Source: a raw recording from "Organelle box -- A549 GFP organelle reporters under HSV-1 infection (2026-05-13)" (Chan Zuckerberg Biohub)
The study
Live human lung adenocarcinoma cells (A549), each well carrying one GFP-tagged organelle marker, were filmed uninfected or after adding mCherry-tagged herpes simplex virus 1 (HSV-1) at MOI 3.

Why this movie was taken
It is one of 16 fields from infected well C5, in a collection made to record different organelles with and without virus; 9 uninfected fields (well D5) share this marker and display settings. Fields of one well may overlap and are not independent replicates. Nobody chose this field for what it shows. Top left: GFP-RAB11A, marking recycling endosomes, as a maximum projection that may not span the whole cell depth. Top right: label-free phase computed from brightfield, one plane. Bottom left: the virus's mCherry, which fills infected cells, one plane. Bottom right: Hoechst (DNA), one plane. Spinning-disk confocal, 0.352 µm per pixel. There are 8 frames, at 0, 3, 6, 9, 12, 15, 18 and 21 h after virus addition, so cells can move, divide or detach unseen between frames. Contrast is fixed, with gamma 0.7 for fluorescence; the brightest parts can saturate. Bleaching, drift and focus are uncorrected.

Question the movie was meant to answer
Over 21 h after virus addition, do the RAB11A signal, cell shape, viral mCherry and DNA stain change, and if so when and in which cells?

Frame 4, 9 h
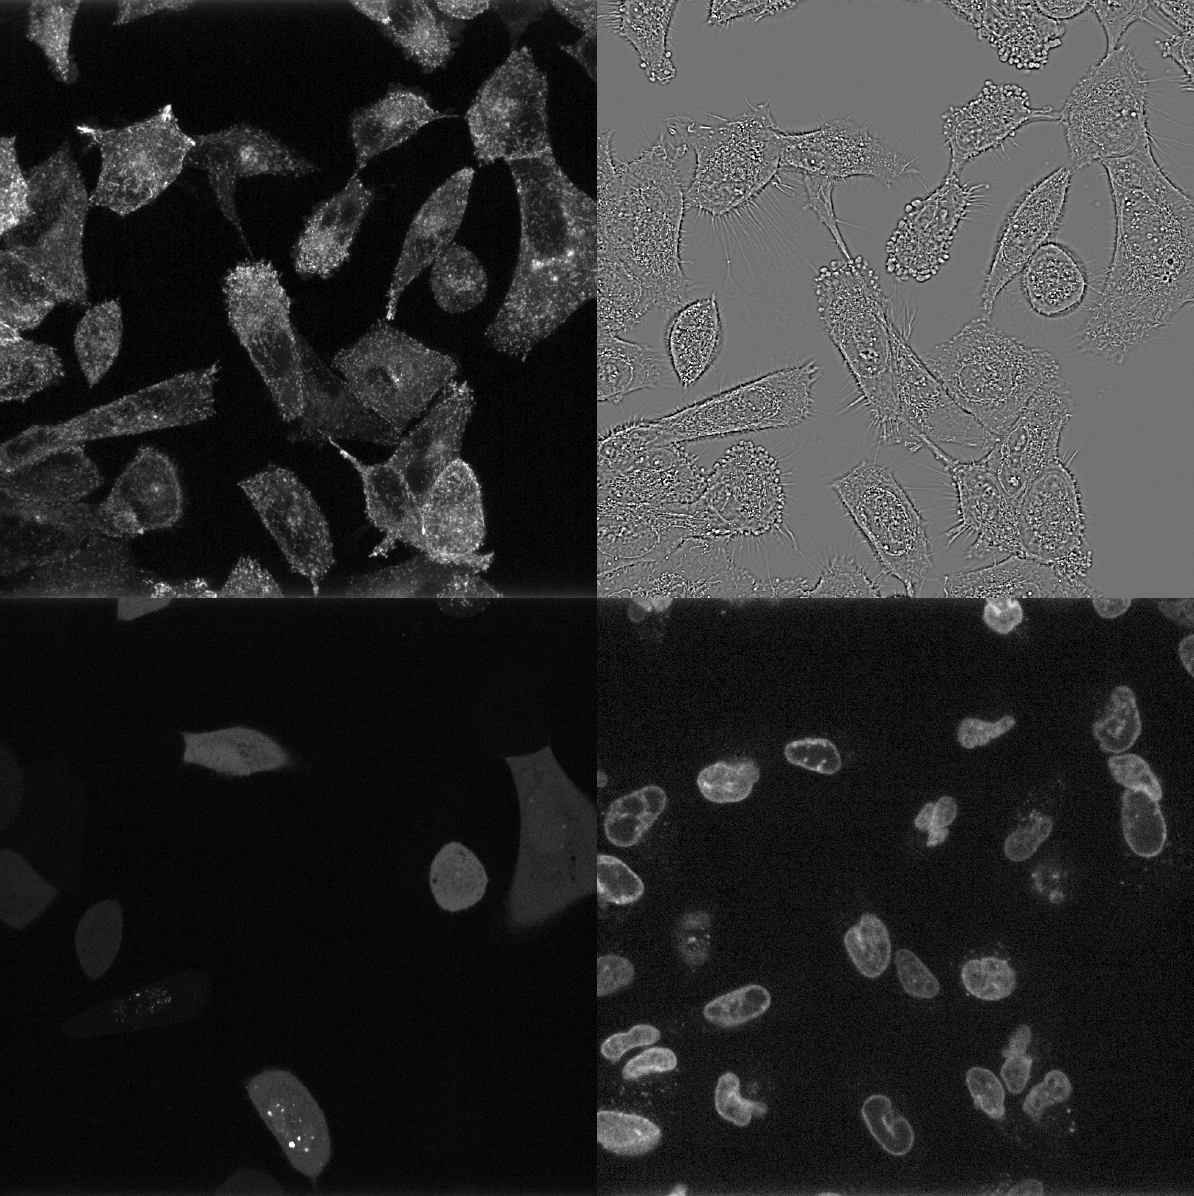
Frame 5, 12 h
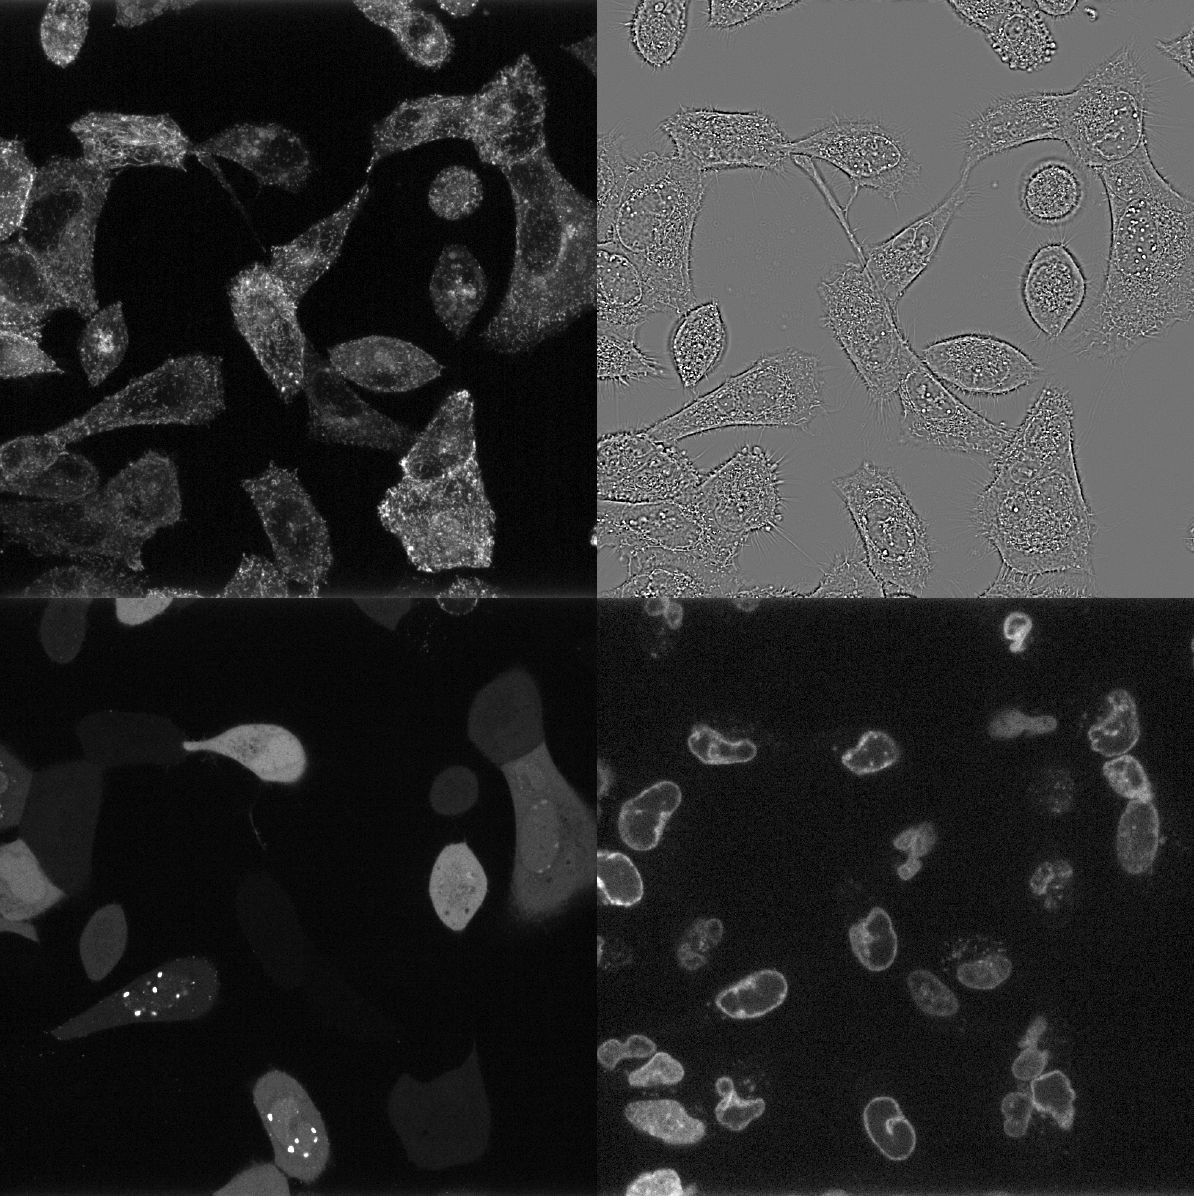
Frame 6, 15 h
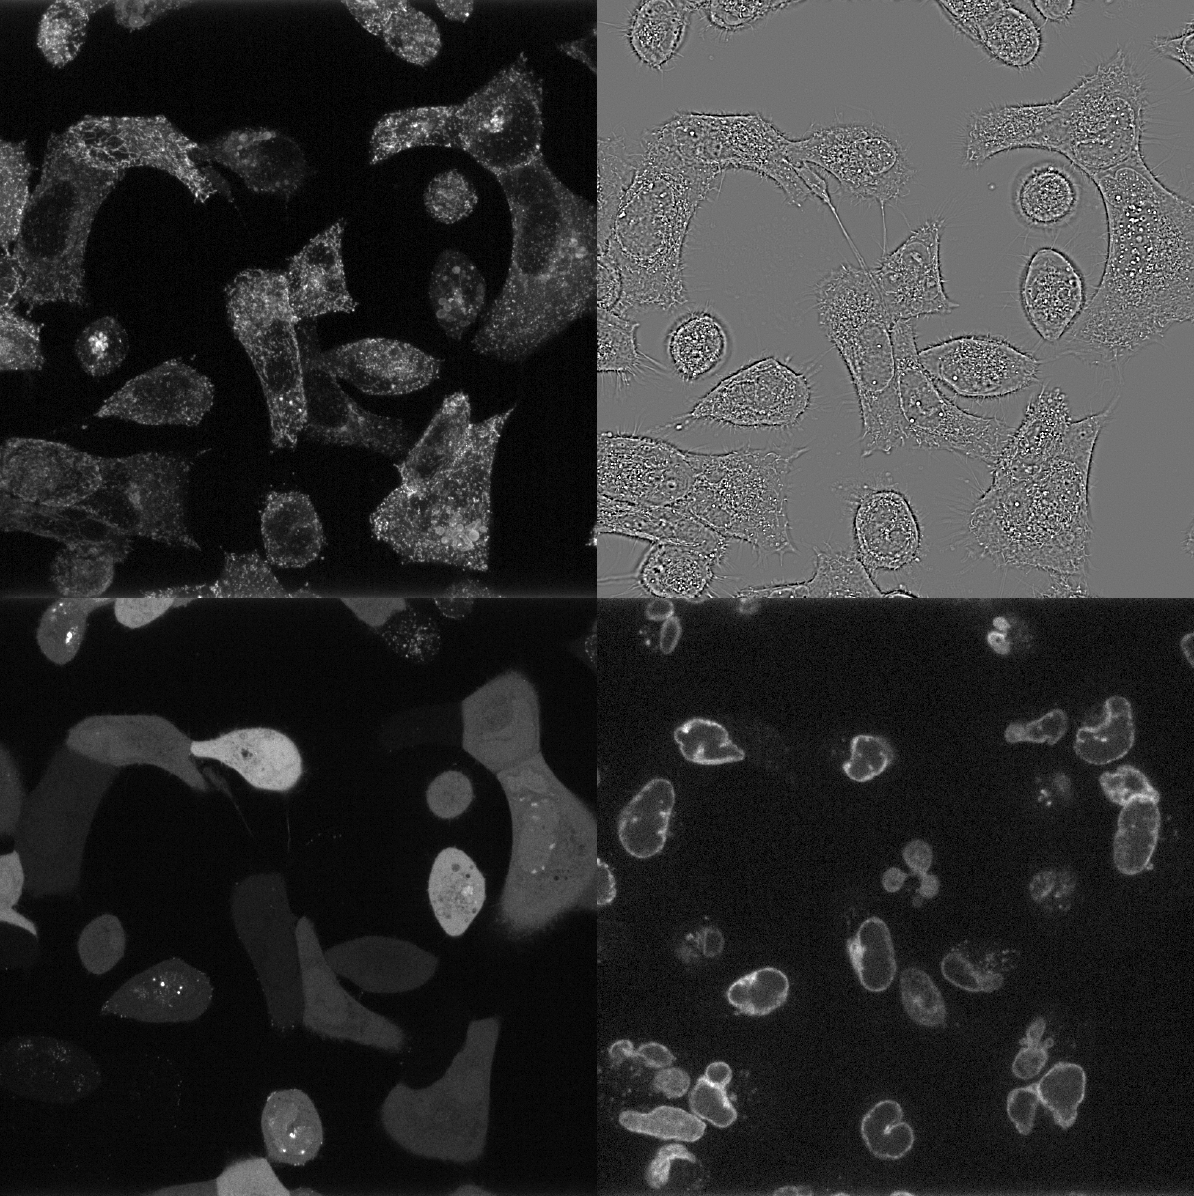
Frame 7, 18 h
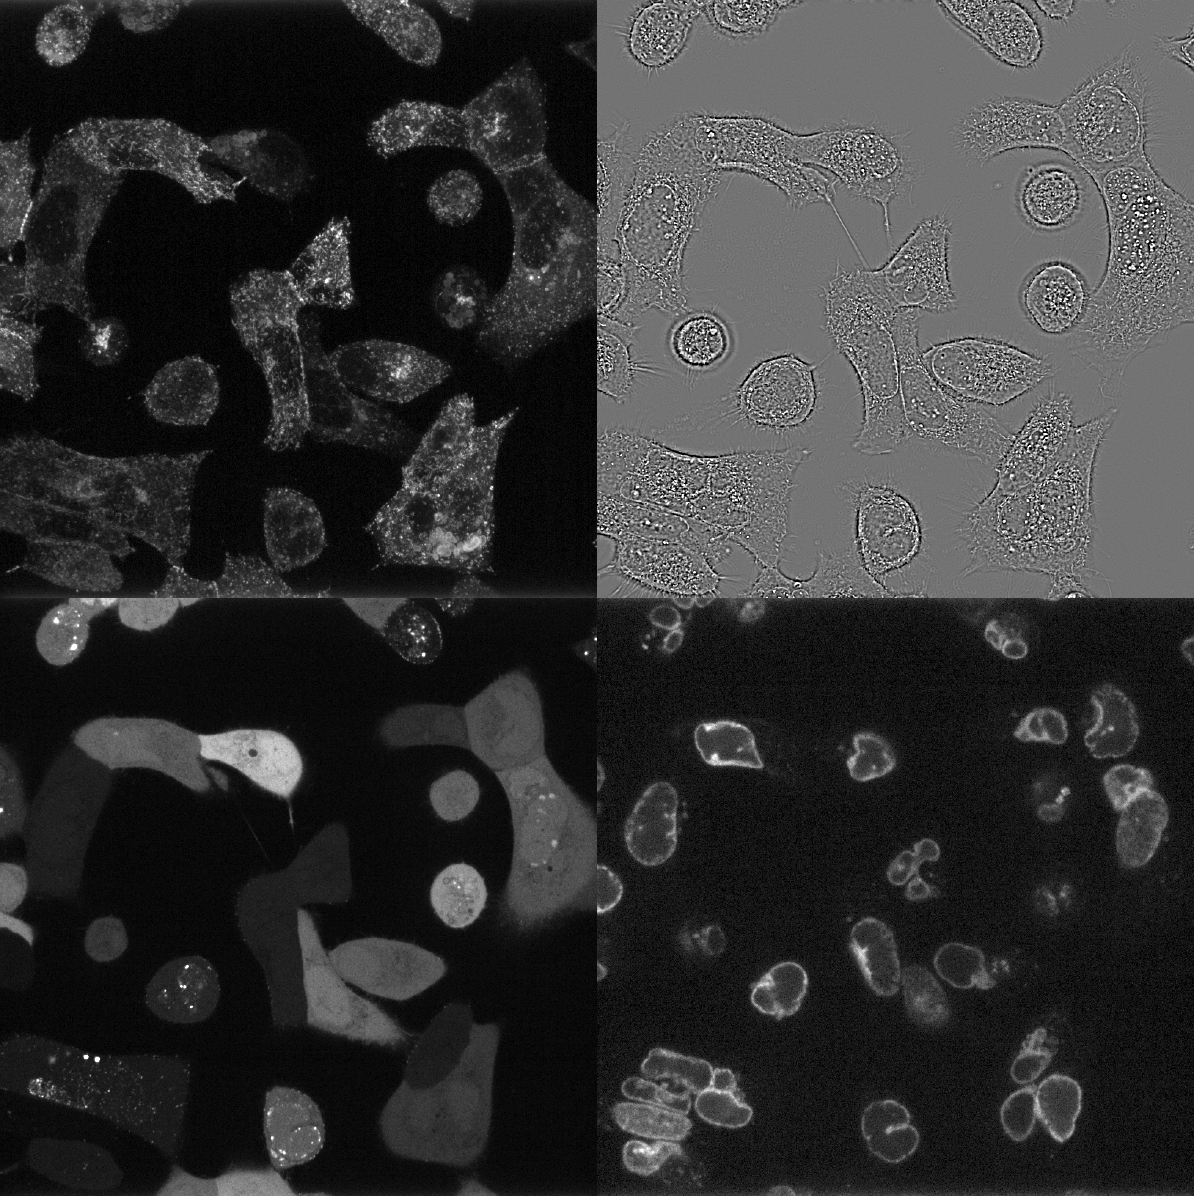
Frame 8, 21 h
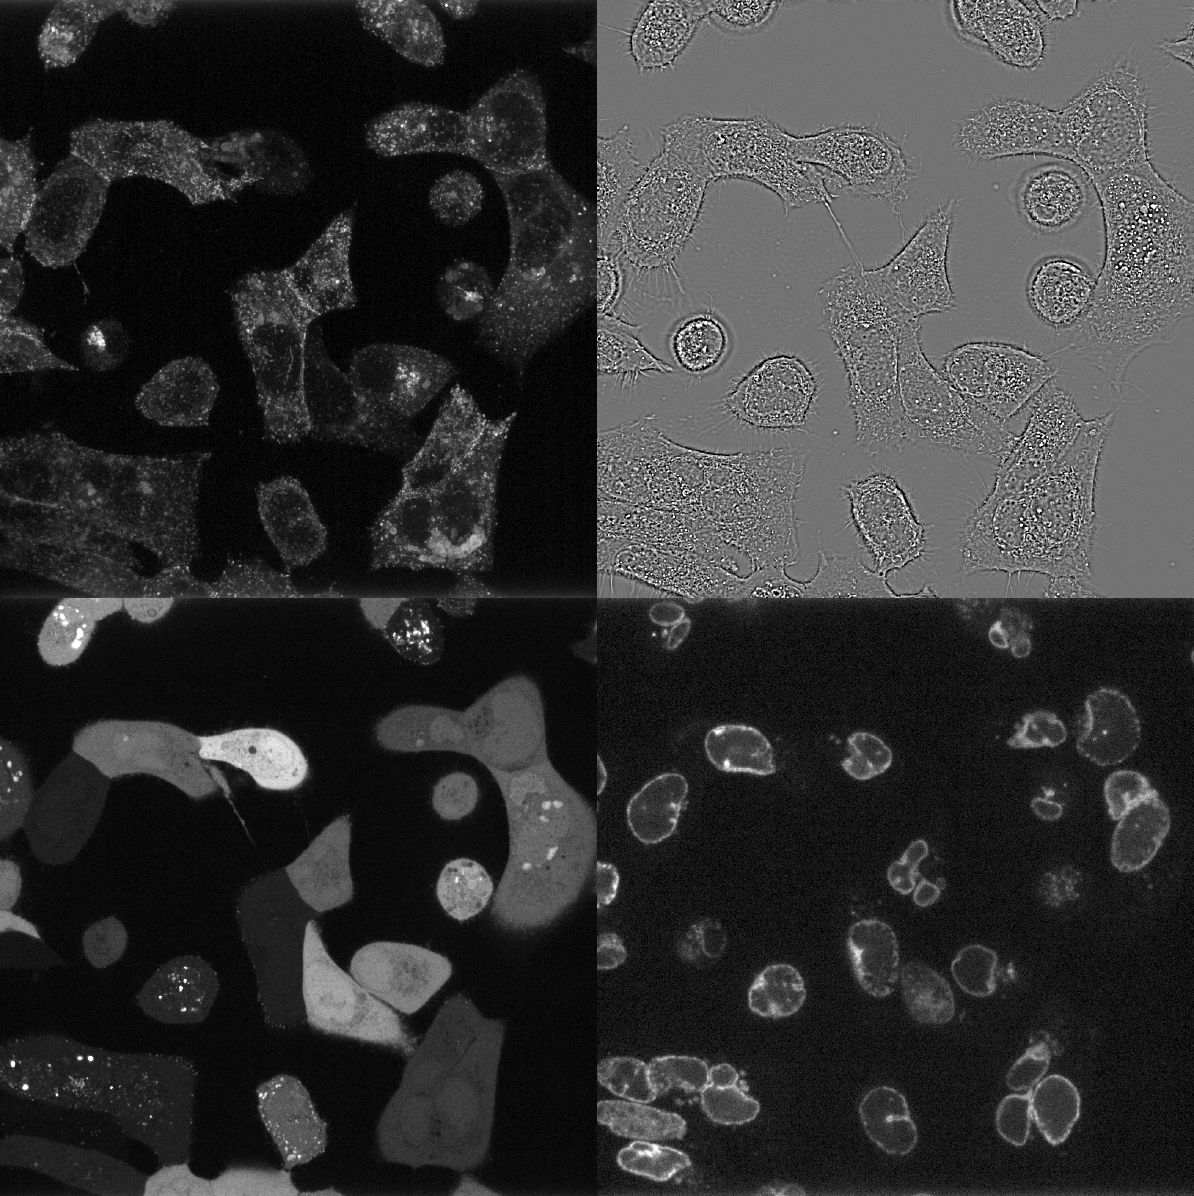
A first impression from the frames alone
Two reporter phenotypes: bright nuclear-region mCherry foci with weak diffuse signal, versus strong diffuse signal with few foci. Seen: several cells have bright discrete mCherry foci although their diffuse mCherry stays low, while the brightest cells, such as the crescent-shaped one, are largely even. Foci go from fine specks to fewer large ones, partly disappear at 15 h and return at 18-21 h in the left-hand cell; in the lower-central cell they follow nuclear lobes. A reporter described as filling cells would not be expected to do this. Inference: foci may be reporter aggregates, capsid or nuclear-egress assemblies, tagged protein in replication compartments, or a distinct infection outcome with limited late expression. Foci moving through one optical plane can explain the fluctuations but not easily the persistent difference between cells.

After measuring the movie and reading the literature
Viral mCherry forms spots in some infected cells
In four filmed fields of cells infected with a red-tagged herpes virus, 33 of 91 cells showed bright red spots, mostly over the nucleus, while the rest glowed more evenly; spotty cells were not generally the dim ones, so the spots are probably ordinary viral-protein assembly or clumping, though what carries the red tag is unknown.

What could not be tested comes first: what the mCherry is fused to, and what the foci contain. The record does not say, and there is no z-stack or staining.

The dots are real. They appear from 9 h in the cells named; the detector finds none in two of two uninfected movies and recovers 220 of 220 implanted dots, even in bright cells. In the left-hand cell strong dots number 3, 13, 5, 8, 10 from 9 to 21 h, confirming the dip at 15 h. Over four infected fields 342 of 432 dots project within nuclei, more than area predicts, but 90 do not. They are not generally on the rim, the lower-central cell excepted.

The two-phenotype description fails as a rule. At 21 h, 33 of 91 cells are focal. Strong dots occur in 5 of 23 dim cells and 11 of 23 bright cells, opposite to the claim. The main movie leans the reader's way (focal cells dimmer, 7 v 16 cells, p=0.44), but in three of three other infected fields focal cells are brighter. Nor do dots simply scale with brightness: the pooled correlation of +0.48 vanishes after noise correction, and becomes -0.50 in the main movie. Two cells also convert, from no strong dots at 9 h to 23 and 15 at 21 h.

What survives is scatter: equally dim cells may hold extremely bright dots or none. Status was unchanged from 15 to 21 h in 47 of 50 cells that stayed put. One optical plane can produce the fluctuations; it does not readily produce this stable difference. The mCherry is not projected or averaged, so projection is not a cause.

A distinct infection outcome is not supported. Chromatin rims are seen in both groups; the rim measure shows no difference but is weak, and focal nuclei are larger.

My explanation, inferred and about 50% likely, is a reporter at least partly fused to a capsid protein, which assembles or clumps in nuclei. Fluorescent VP26 is known to give single dots, grainy nuclei and aggregates in a fraction of cells, depending on tag, cell type and time (PMC3432071). VP26-mCherry with Hoechst has been filmed live (PMC8673650). Against it, 58 of 91 cells have few or no strong dots at 21 h, some very bright. Aggregating free mCherry or a mixed stock remains possible.

New here is only the per-cell comparison, in one well. This is best filed as a case of a known kind; identifying the construct would settle most of it.

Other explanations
1. Free mCherry that aggregates or enters acidic compartments (22%). For: record's wording; many even cells; 90/432 foci outside nuclear outlines. Against: most foci project in nuclei, so lysosomes cannot easily explain most (one plane; a vesicle just above or below is possible); foci arise in L28 at D=0.013 while the crescent cell at 0.143 has none >0.08, so concentration alone does not set them.
2. Mixed stock or partial tag loss (15%). For: persistent difference at matched diffuse level. Against: intermediates, conversion in R17 and R24, likely co-infection at MOI 3. Untested.
3. Distinct infection outcome with limited late expression (8%). For: in the main movie focal cells tend to be dimmer (p=0.44). Against: the reverse in 3/3 other fields; Hoechst rim/core 0.72 v 0.80, p=0.35, and larger nuclei in focal cells. That rim measure is weak: its values lie below 1 even where a rim is visible, so its null is not decisive; by eye rims occur in both groups.
4. Optical plane, debris or display artefact alone (5%). A focal shift can explain the 15 h dip. Status mostly persists: of 50 cells that stayed put, 13/14 focal and 34/36 non-focal at 15 h kept their status at 21 h. Controls are empty.
GFP bleed-through: focus/ring GFP 0.95, 0.74, 0.99 in three fields but 1.25 in the main movie, so unlikely but not zero there; Hoechst is 1.15-1.20, as expected if foci are nuclear.

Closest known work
PMC3432071 (opened): nearest. HSV-1 with fluorescent VP26; nuclei scored none/single/grainy/aggregate; with one GFP-VP26 construct aggregates in 25% of nuclei at 6 h and 70% at 10 h, depending on tag, site, cell type and time. Same: nuclear foci and grainy nuclei in a fraction of cells. Differs: fixed Vero/RPE cells and known fusion. Left as new here: only a per-cell comparison of focus with diffuse signal over time in A549, with unknown tag.
PMC8673650 (opened): live HSV-1 VP26-mCherry with Hoechst on a spinning disk; capsids concentrate in chromatin-empty regions. Same colours and method; Vero, known tag, no cell classes in passages read.
PMC12716837 (opened): eYFP-VP26 nuclear and juxtanuclear puncta/clusters at 16 h in U2OS; about assembly mutants.
PMC6570482 (opened): ICP4 in single HSV-1 cells goes diffuse, foci, cytoplasmic foci, with wide variability; different protein.
PMC10374626, PMC10901367, PMC2913958: seen only as search results, not opened.

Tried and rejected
Rejected: two classes with opposite focus and diffuse levels. Also dropped after a check: 'focus strength rises with diffuse level', because it disappears after noise correction. No difference found: Hoechst rim/core (weak measure). Not enriched: nuclear rim overall. Incoming particles at 0 h: faint specks no more frequent than in uninfected fields (10, 3, 7, 10 v 1, 12). Limits: watershed regions merged by hand, crowded cells and overlapping nuclei; whole-frame counts in a check include cell edges; saturation. Projection cannot be the cause, since mCherry is one plane with no averaging over depth; the single slice and 3 h sampling can create apparent loss and return of foci. Gamma was undone before measuring; size reduction can merge or hide small foci but cannot create bright ones.

